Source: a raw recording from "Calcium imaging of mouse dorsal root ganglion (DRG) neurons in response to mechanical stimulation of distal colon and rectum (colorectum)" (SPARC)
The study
The authors image mouse dorsal root ganglia (DRG) ex vivo, still connected to the colorectum, to map which sensory neurons respond to mechanical and chemical stimulation of the gut. Many ganglia (T12 to S1) were recorded; only a small share of a ganglion's neurons serve the colon.

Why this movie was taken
It is one of many routine recordings, not chosen for what it shows, and may be uneventful. L1 ganglion, mouse 20200827, zymosan group. VGLUT2 neurons express GCaMP6f (brighter when calcium rises); widefield. The stimulus, inferred from the file name, is probably graded colorectal distension (steps from 15 to 60 mmHg); onset times are not recorded. Left: fluorescence, reduced in size. Right: same field, aligned, each spot's rise over baseline relative to its surroundings (black none, white 6%), lightly smoothed in space and time; it hides field-wide changes, and focus shifts, movement or debris can light it up. Rings or crescents appearing when tissue shifts are probably dust on the optics. 175 frames, one in 7 of 1225, so brief events can be missed. No time stamps (complete recordings of the series last about 30 to 35 s); scale not recorded.

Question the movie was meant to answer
Do any neurons in this ganglion change their calcium signal during the recording, and if so which, when and for how long?

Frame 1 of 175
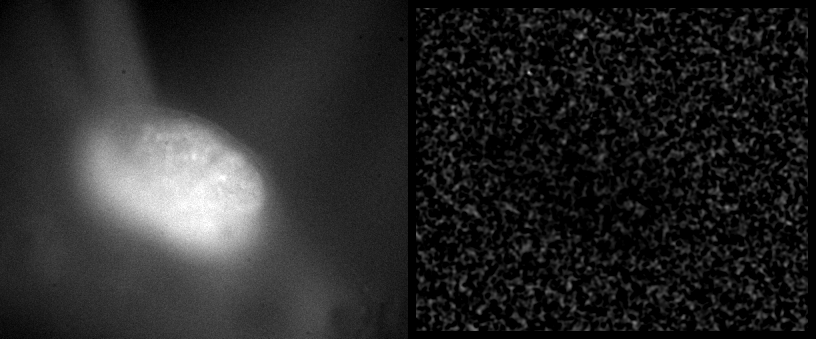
The L1 dorsal root ganglion houses the cell bodies of sensory neurons that each send one axon branch out to the body and another into the spinal cord. VGLUT2-lineage neurons, the glutamatergic majority of such ganglia, carry GCaMP6f, so the ganglion glows as a compact oval joined to a dimmer strand of nerve or root. Individual rounded somata can be made out mainly along the upper and far edge, where the surface is in focus; elsewhere, light from deeper, overlapping neurons merges into haze, so a response there would be diluted.

Colonic afferents are probably a small minority here, since most L1 neurons serve other targets. Distending the gut should stretch their endings, open mechanosensitive channels and trigger spikes; spikes invading the soma open voltage-gated calcium channels, and GCaMP brightens, then decays over a second or so as calcium is cleared. Zymosan treatment, in other work, inflames or sensitizes the colon and can lower these thresholds.

At this moment the neurons appear to be at rest: the change map holds only fine noise, with no soma-sized rise within the ganglion. The one tiny bright point lies over the nerve strand, beside a dark speck, and is probably debris. Resting brightness itself reflects indicator content and depth as much as calcium.

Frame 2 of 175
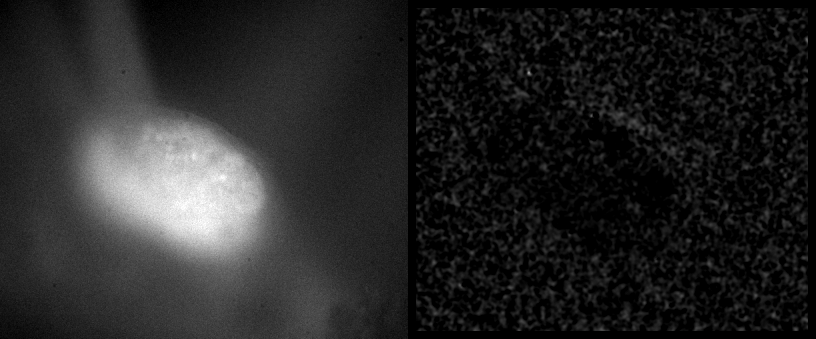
The neurons still look quiet, since no soma-sized spot of GCaMP signal has risen within the ganglion. What has appeared is a faint, diffuse strip following the ganglion's far upper margin, while the tissue just inside that margin reads darker than its surroundings. A responding neuron would instead light up as a discrete rounded cell body, usually leaving its neighbours unchanged.

The resolved somata have not moved measurably between the two frames, so a tug on the ganglion explains this pair poorly. The ganglion as a whole is also about 1% dimmer. Something out of focus above the tissue, such as a particle in the bath, could be shading the neurons beneath it, with the strip outside the margin partly a product of comparing each spot with its dimmed surroundings. A joint fall in neuronal calcium is possible but would not follow the organ's edge. Nothing here shows that distension has begun, and a weak response from deep neurons could be lost in the haze, so silence applies only to the cells that can be resolved.

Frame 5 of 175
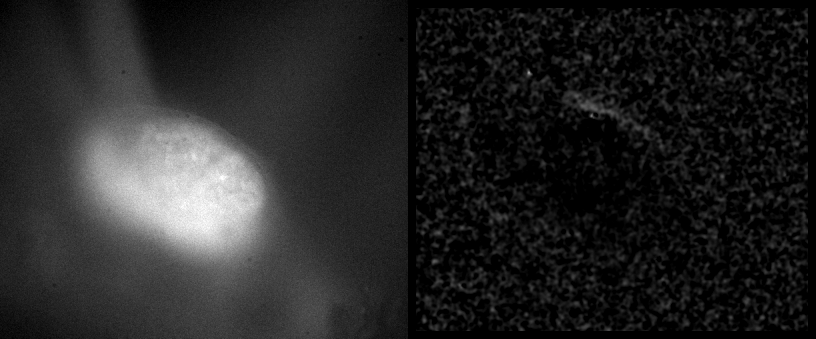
A passing shade still dims part of the ganglion while its resolvable neurons stay quiet. The strip along its upper margin has become stronger and more compact, and is now concentrated toward the end where the nerve strand joins. Its far end has faded, and the darker zone inside the border has moved the same way. GCaMP rising in a neuron should stay fixed to one cell body, so a band that slides along the border is not calcium in one cell. The resolved somata keep their places to within about 0.2% of the ganglion's length, so a tilt or slide of the tissue is an unlikely source; an out-of-focus particle drifting overhead fits better. A second tiny point beside a dark speck at the margin, like the one over the strand, is probably dust.

If this recording lasted as long as others in the series, the interval is only about half a second. Any colonic afferents among the resolved cells have not visibly responded, and a weak signal beneath the strip or the shade could be masked.

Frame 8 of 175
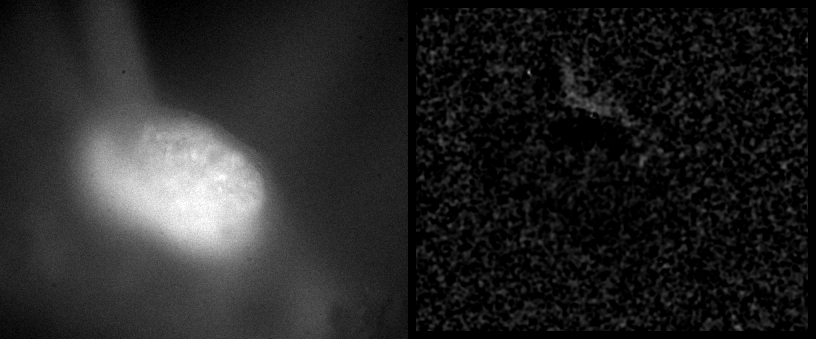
The shade keeps moving across the ganglion, and the resolved neurons show no convincing calcium response. The faint rise that followed the ganglion's upper margin now turns the corner and runs up the adjoining edge of the nerve strand, while the zone just inside the margin has darkened into a more compact patch. Axons firing should brighten the strand along its own course, but this rise hugs its border and the background beside it. The somata shift by less than half a percent of the ganglion's length, too little to suggest that the organ is rolling. A particle out of focus, dimming the neurons under it and perhaps scattering their glow onto the dark background, fits better.

A small faint spot has appeared at the far upper edge, among the sharply focused somata, and persists over the last two frames. It could be the start of a response in one neuron, but it does not stand above the cell's own noise in the fluorescence, so I would not count it.

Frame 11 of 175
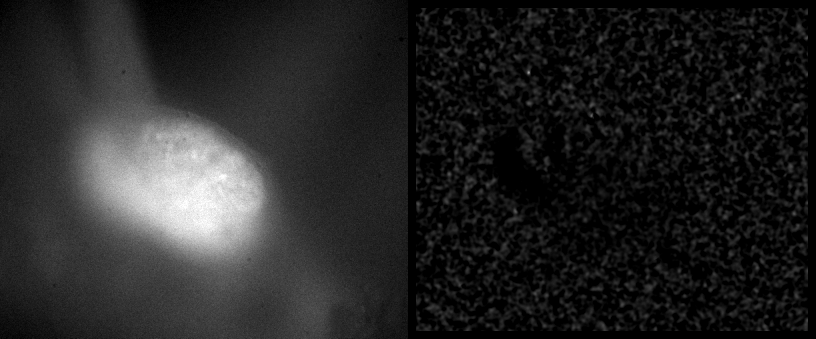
The moving shade now crosses the far end of the ganglion while its resolved neurons stay silent. The rise along the upper margin and strand edge fades together over about half a second, and the small spot at the far upper edge fades with it, so it gives no evidence of firing.

The relative darkening has meanwhile left the upper margin and lies over the blurred end of the ganglion beneath the strand, where the fluorescence itself is lower. A group of neurons lowering their calcium together is possible, but a compact patch that passes over different cells within a few frames is better explained by something drifting above them and blocking their light. The somata remain nearly still throughout, which argues against tilt. The two tiny points beside dark specks persist, as dust would. Nothing here shows that colonic afferents have been activated, and neurons under the shade could not be judged while it passed.

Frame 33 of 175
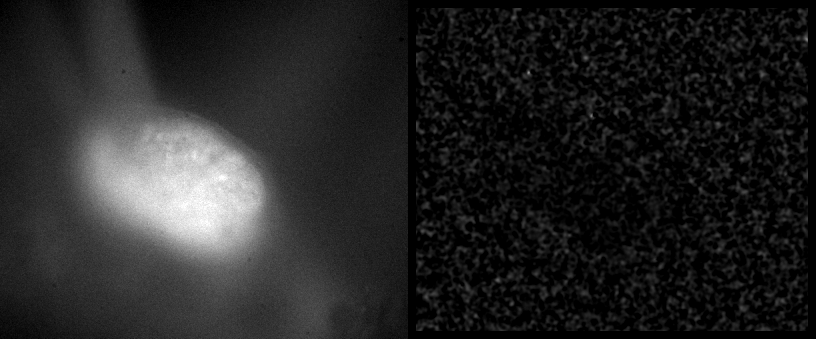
The resolved neurons stay at rest for what is probably about four seconds: no soma-sized GCaMP rise appears and holds its place in the ganglion. Any colonic afferents among them have either not been stimulated yet or are below the threshold at which their spikes would raise somatic calcium detectably. Weak responses in the deep, blurred cells remain possible.

The dark patch clears the blurred end of the ganglion by about frame 15. A fainter one then lies beyond it, over tissue with no visible somata, and is gone soon after frame 22. A drop in neuronal calcium could not travel off the ganglion, so its path supports an out-of-focus particle drifting through the bath and shading successive areas.

With that gone, the ganglion gives a steady baseline against which a fixed, cell-sized rise should stand out.

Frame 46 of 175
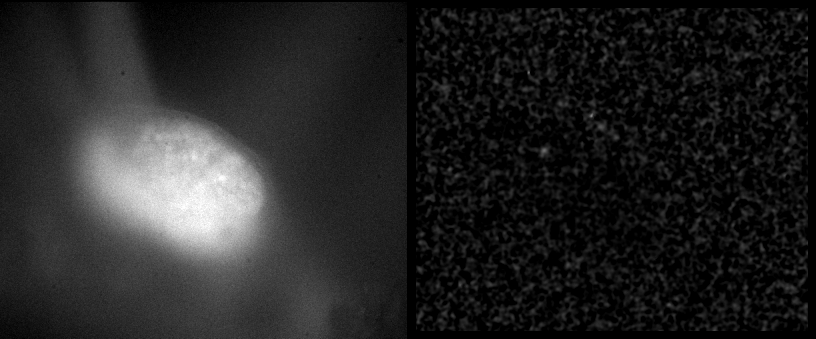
One neuron fires here, most probably: after roughly two more quiet seconds, a compact, soma-sized rise appears at frame 46 inside the ganglion, near the end where the nerve strand joins and at the border of the resolved cells. Its fluorescence stands about 3% above its surroundings, against frame-to-frame noise of about 0.5%, and was at baseline one sampled frame earlier, so it emerged within about a fifth of a second. That speed suits spikes opening somatic calcium channels. In lumbosacral ganglia of the same kind of mouse, single action potentials raised GCaMP6f by about 3% or more (PMC6513768), so one or a few spikes could be enough.

The rise fills one spot while its surroundings stay quiet, and the resolved somata do not shift between these frames, so movement is a poor explanation. A fainter patch just inside the upper margin is less certain, because it is elongated and lies beside one of the dust points. Whether the spikes came from the gut cannot be told from this event.

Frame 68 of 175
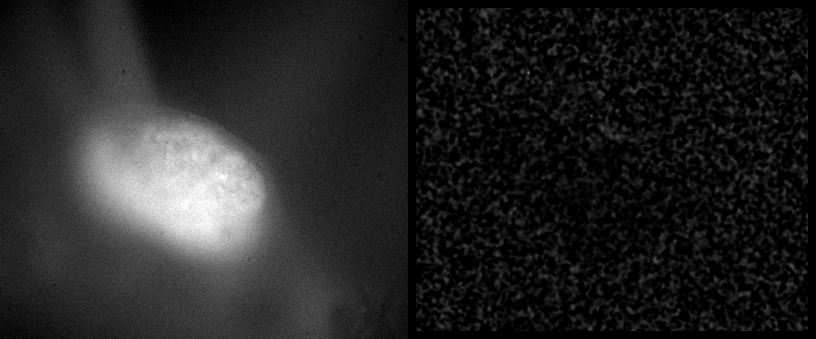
The neuron that fired near the nerve-strand end recovers quickly: its signal falls in place to about 2% and then 1% over the next two sampled frames, is back at baseline by frame 49, probably about half a second after the peak, and does not return through frame 68. A sharp rise followed by a fading tail on one fixed soma is what a brief calcium load being pumped out should look like, and a passing speck or tissue shift would not produce it. Maintained firing would have kept the soma bright, so this was a single spike or a short burst. That does not rule out a gut afferent, since colorectal afferents near threshold fire only a few spikes to a stimulus lasting seconds in other recordings (PMC6513768).

The fainter patch just inside the upper margin comes and goes without sharpening into one rounded cell body. Its place beside the dust point favors slight displacement, although a weak rise in one or two neurons there cannot be excluded. All other resolved somata stay at rest for what is probably about four seconds, so several afferents have not been recruited together.

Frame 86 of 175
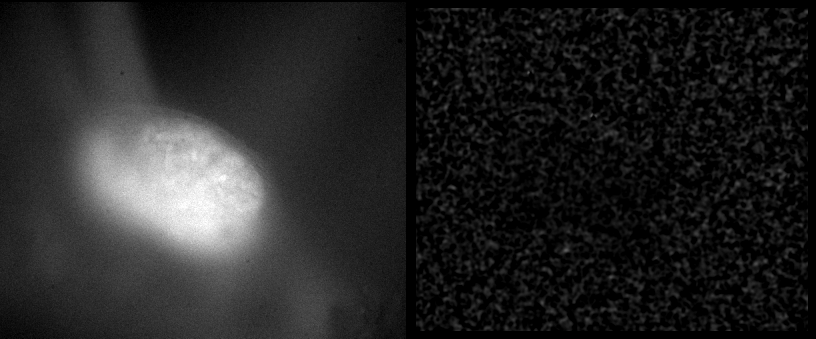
The neurons remain essentially at rest for probably another three seconds or so: no rounded, soma-sized GCaMP rise appears and holds its place, and the neuron that fired near the nerve-strand end stays silent. Its one brief event has not been repeated, which fits sparse firing rather than a maintained response.

The faint patch just inside the upper margin strengthens briefly around frame 77, weakens by frame 80 and is almost lost in the noise by frame 83. It is stretched along the ganglion's border, rather than filling one cell body, and lies near the dust point, so slight displacement still explains it best; the somata are by now drifting slowly sideways. A weak burst shared by a few neighbouring neurons is possible, but should have picked out separate somata in this relatively sharp region.

By about halfway, the resolved cells give no sign of sustained afferent recruitment. Either strong distension has not reached their endings, or few of these neurons serve the colon; the frames cannot separate the two.

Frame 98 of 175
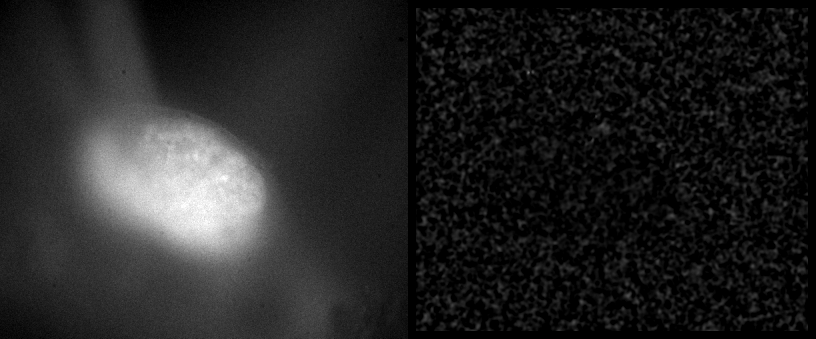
The neurons stay at rest for what is probably another two seconds. No cell body raises its GCaMP signal and holds it, and the neuron that fired near the nerve-strand end remains silent. A faint streak returns along the inside of the upper margin around frame 90 and is lost by frame 94, much as it did earlier. Repeated rises that follow the border and sink back into noise fit small displacements of the tethered ganglion, which is drifting slowly, better than a group of neurons firing.

At frame 98 a slightly more compact patch stands just inside that margin, among the resolved somata. It could be the start of a weak burst in one neuron, but it barely exceeds the noise and lies in the same motion-prone zone, so I would not count it unless it strengthens and stays on one cell. If distension is under way, it has not produced detectable sustained firing in these cells.

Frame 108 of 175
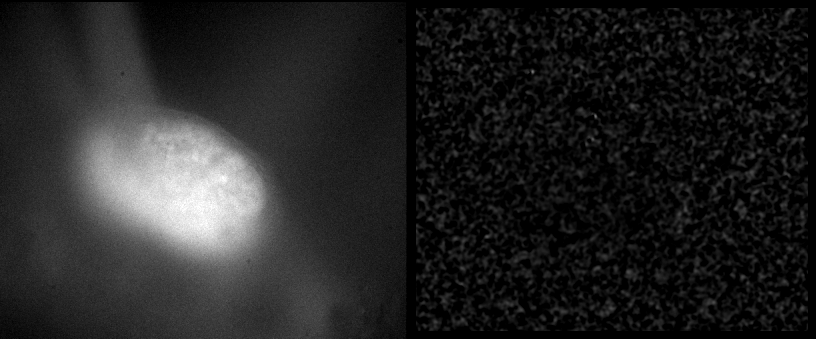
The neurons stay at rest for probably another two seconds, and the candidate at frame 98 does not develop: the compact patch just inside the upper margin is lost in the noise by frame 100. A rise that weak and brief gives no real evidence of firing, so I would not count it. The neuron that fired near the nerve-strand end gives no further rise.

The ganglion itself shifts slightly again by about frame 106, by less than 1% of its length. The tiny point at the upper margin returns from about frame 103, and a small mark that starts around then among the resolved somata looks by frame 108 like a broken ring. It is smaller than a cell body and hollow, whereas somatic calcium should brighten the whole soma, and it sits on a small dark speck that is visible in the fluorescence, so displaced dust explains it. The tug might come from the gut through the attached nerve, but bath flow or slow drift of the preparation could do the same. If distension is moving the tissue, no resolved afferent has visibly answered it during these frames.

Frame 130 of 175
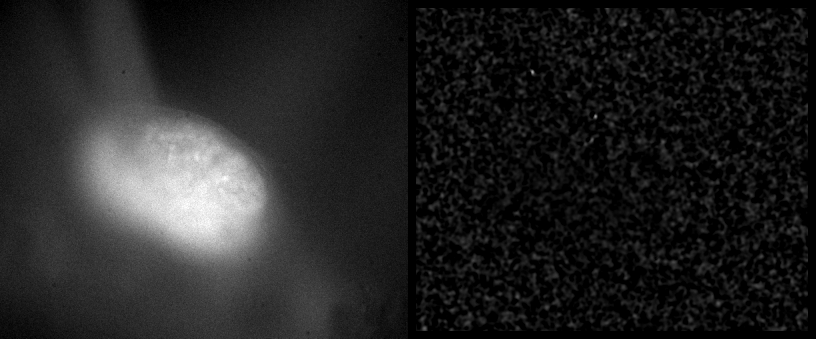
The neuron near the nerve-strand end fires again: a soma-sized rise appears at frames 123 and 124, falls at 125 and is gone by 126. It stands about 2% above its surroundings in two successive frames, against noise of about 0.5%, and was at baseline at frame 122, so it rose within about a fifth of a second and lasted about half a second. It lies on the same spot as the frame 46 event, to within about a third of a cell's width, and the resolved somata barely move across these frames. One cell firing a second spike or short burst, probably 13 to 15 seconds after the first, is the best reading. DRG neurons can fire spontaneously after inflammation in other work (PMC11017743), but a weak answer to gut stretch would look the same.

No other resolved soma brightens over what is probably four seconds, and none stays bright. The points beside the dark specks strengthen while the ring seen at frame 108 reduces to a tiny point or streak, as dust would while the tissue drifts. Movement alone has therefore not recruited these neurons detectably.

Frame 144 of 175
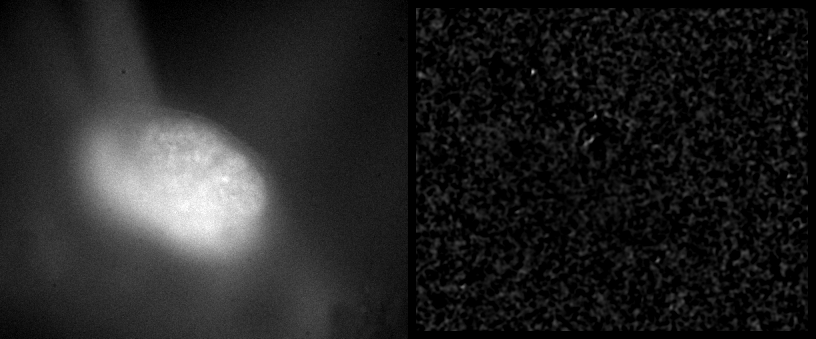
The ganglion is slowly shifting while its resolved neurons stay at rest. Over probably two to three seconds, no soma brightens as a whole, and the neuron that fired at frames 46 and 123 stays silent.

The growing signal among the somata is the remnant of the frame 108 ring, which lengthens into a thin, bent streak by frame 139 and persists at frame 144 with a darker zone beside it. Calcium entering through somatic channels should fill a rounded cell body. A narrow bright line paired with a dark neighbour, lying on a dark speck, fits tissue drifting past dust on the optics: the somata have moved another half percent or so of the ganglion's length since frame 130. Tiny points also strengthen over the nerve strand and well away from the ganglion, where no neurons are visible, which supports displacement.

Gut filling could be tugging the attached nerve, but so could slow drift of the preparation. Either way, no resolved afferent shows sustained firing; a weak response beneath the streak could be masked.

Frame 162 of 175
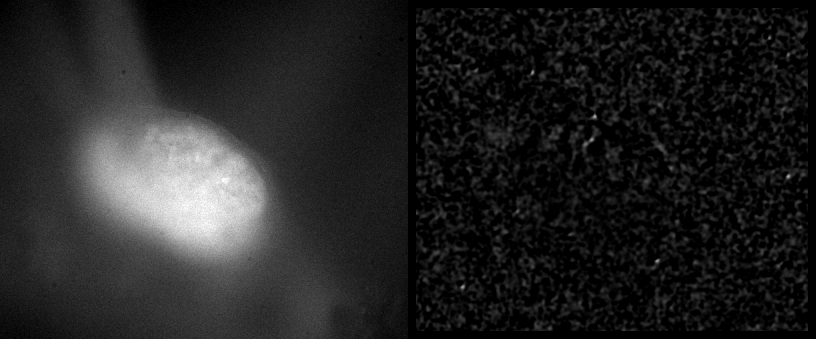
The neuron near the nerve-strand end fires a third time: a soma-sized rise appears on its spot at frame 155, about 3% above its surroundings, from baseline at 154. It fades by about 156 to 157, so it lasted a few tenths of a second. It comes probably about six seconds after the frame 123 event, less than half the previous gap. The resolved somata move little across these frames, and the rise fills a rounded cell body, so a spike or short burst explains it better than drift. No other soma brightens as a whole, and nothing is sustained.

The ganglion meanwhile stays displaced. The bent streak among the somata dims around frames 150 to 153 and recovers by frame 162 without filling out into a cell body. By then a thin line also traces the far upper margin, and points well away from the ganglion are bright too; shared movement past dust explains these.

A faint, broad haze lies over the blurred outer end beneath the nerve strand. Deep neurons firing weakly could look this diffuse, but the outer end does not brighten relative to the rest of the ganglion in the fluorescence itself, so I would not count it.

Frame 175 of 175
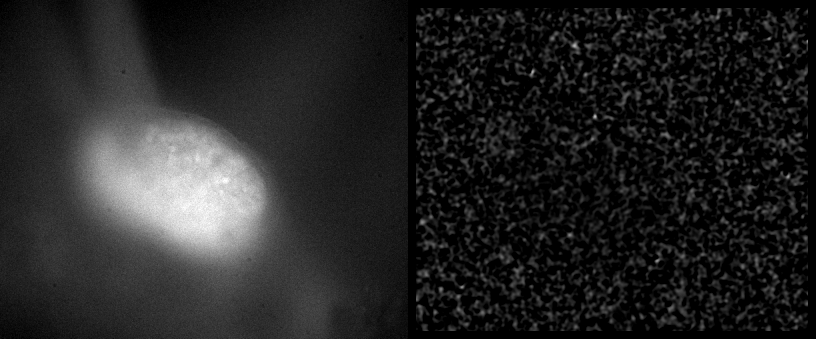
The same neuron fires a fourth time, and sooner: its soma rises at frame 165, stays up at 166, falls at 167 and is back at baseline by 168. The rise is about 3% above its surroundings, from baseline at frame 164, and lasts about half a second. The displacement points and bent streak barely change across those frames, and the somata stay still, so movement explains it poorly.

The spot matches the events at frames 46, 123 and 155 to within about a third of a cell's width, and moved sideways with the drifting tissue rather than staying with the dust. One neuron firing single spikes or short bursts is therefore the best reading, at gaps of probably 13 to 15, then about 6, then about 2 seconds. The shortening gaps could reflect a rising drive, such as higher distension steps reaching this cell's threshold, or spontaneous firing perhaps favored by zymosan; without onset times, and with only four events, the frames cannot say.

All other resolved somata stay at rest to the end, and none shows sustained recruitment. The last frame's coarser speckle spans tissue and background alike, so it is noise, not activity.

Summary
The L1 ganglion houses sensory neurons whose distant endings convert stimuli such as gut stretch into spikes. Spikes reaching the soma open calcium channels, and GCaMP6f in the VGLUT2 neurons brightens. Over the recording (probably 30 to 35 s; times below assume this), one neuron toward the nerve-strand end fired briefly four times, peaking at frames 46 (about 8 to 9 s), 123 to 124 (21 to 25 s), 155 (27 to 31 s) and 165 to 166 (28 to 33 s). Each rise was about 2 to 3%, appeared within one sampled frame and was gone within about half a second. No other resolved neuron changed convincingly. In frames 2 to 22 (first 4 s), a moving dark patch crossed the ganglion and travelled off it, with a bright strip beside the upper margin early in its passage, while the somata barely moved; a drifting out-of-focus particle probably explains both. From about frame 75 the tissue drifted slowly, by about 2% of the ganglion's length by the end, lighting dust points and a bent streak on a dark speck.

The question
Yes, for one neuron: it changed four times, each for about half a second or less. The rises are four to seven times the noise in the fluorescence itself, share one spot to within about a third of a cell's width, and occur without a tissue jump, so calcium in a single cell is the best reading. The same test applied across the ganglion found no comparable event elsewhere, and no neuron showed a sustained rise. In other work single spikes raised GCaMP6f in such neurons by about 3% or more (PMC6513768), so each event could be one or a few spikes. Missing onset times prevent any link to distension. Silence applies only to the resolved cells: deep neurons blur together, one-in-seven sampling can miss brief events, and the map hides ganglion-wide changes, although the fluorescence shows a slow overall decline, probably bleaching, and no sustained ganglion-wide rise.

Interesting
1. One neuron fired at shortening gaps, about 13 to 15 s, then about 6 s, then about 2 s. I am fairly confident of the events, but not of their cause. Rising pressure steps could drive this, since colorectal afferents near threshold fire only a few spikes (PMC6513768); spontaneous firing, seen in DRG after inflammation elsewhere (PMC11017743), could do the same, and four events are too few to prove a trend. Full-rate traces aligned with pressure, with unstimulated and saline-treated ganglia, would test it.

2. Almost no cell responded at this focus. In a companion recording of apparently the same ganglion at another depth, one neuron elsewhere waxed and waned for seconds, and a spot at about the position of this neuron gave brief rises at frames 44 and 48, so the silence here may partly reflect depth. Few of these cells may serve the colon: in lumbosacral ganglia about 3% of VGLUT2 neurons do (PMC6513768). Retrograde labelling, several focal planes and a positive control such as nerve stimulation would separate these explanations.

3. A faint, broad haze built up over the blurred outer end in the second half. It grew in step with the tissue drift, and that end did not brighten relative to the rest in the fluorescence itself, so displacement is more likely than deep neuronal activity. Confidence that it is calcium is very low. Confocal or two-photon imaging with a calcium-insensitive reference label would settle it.

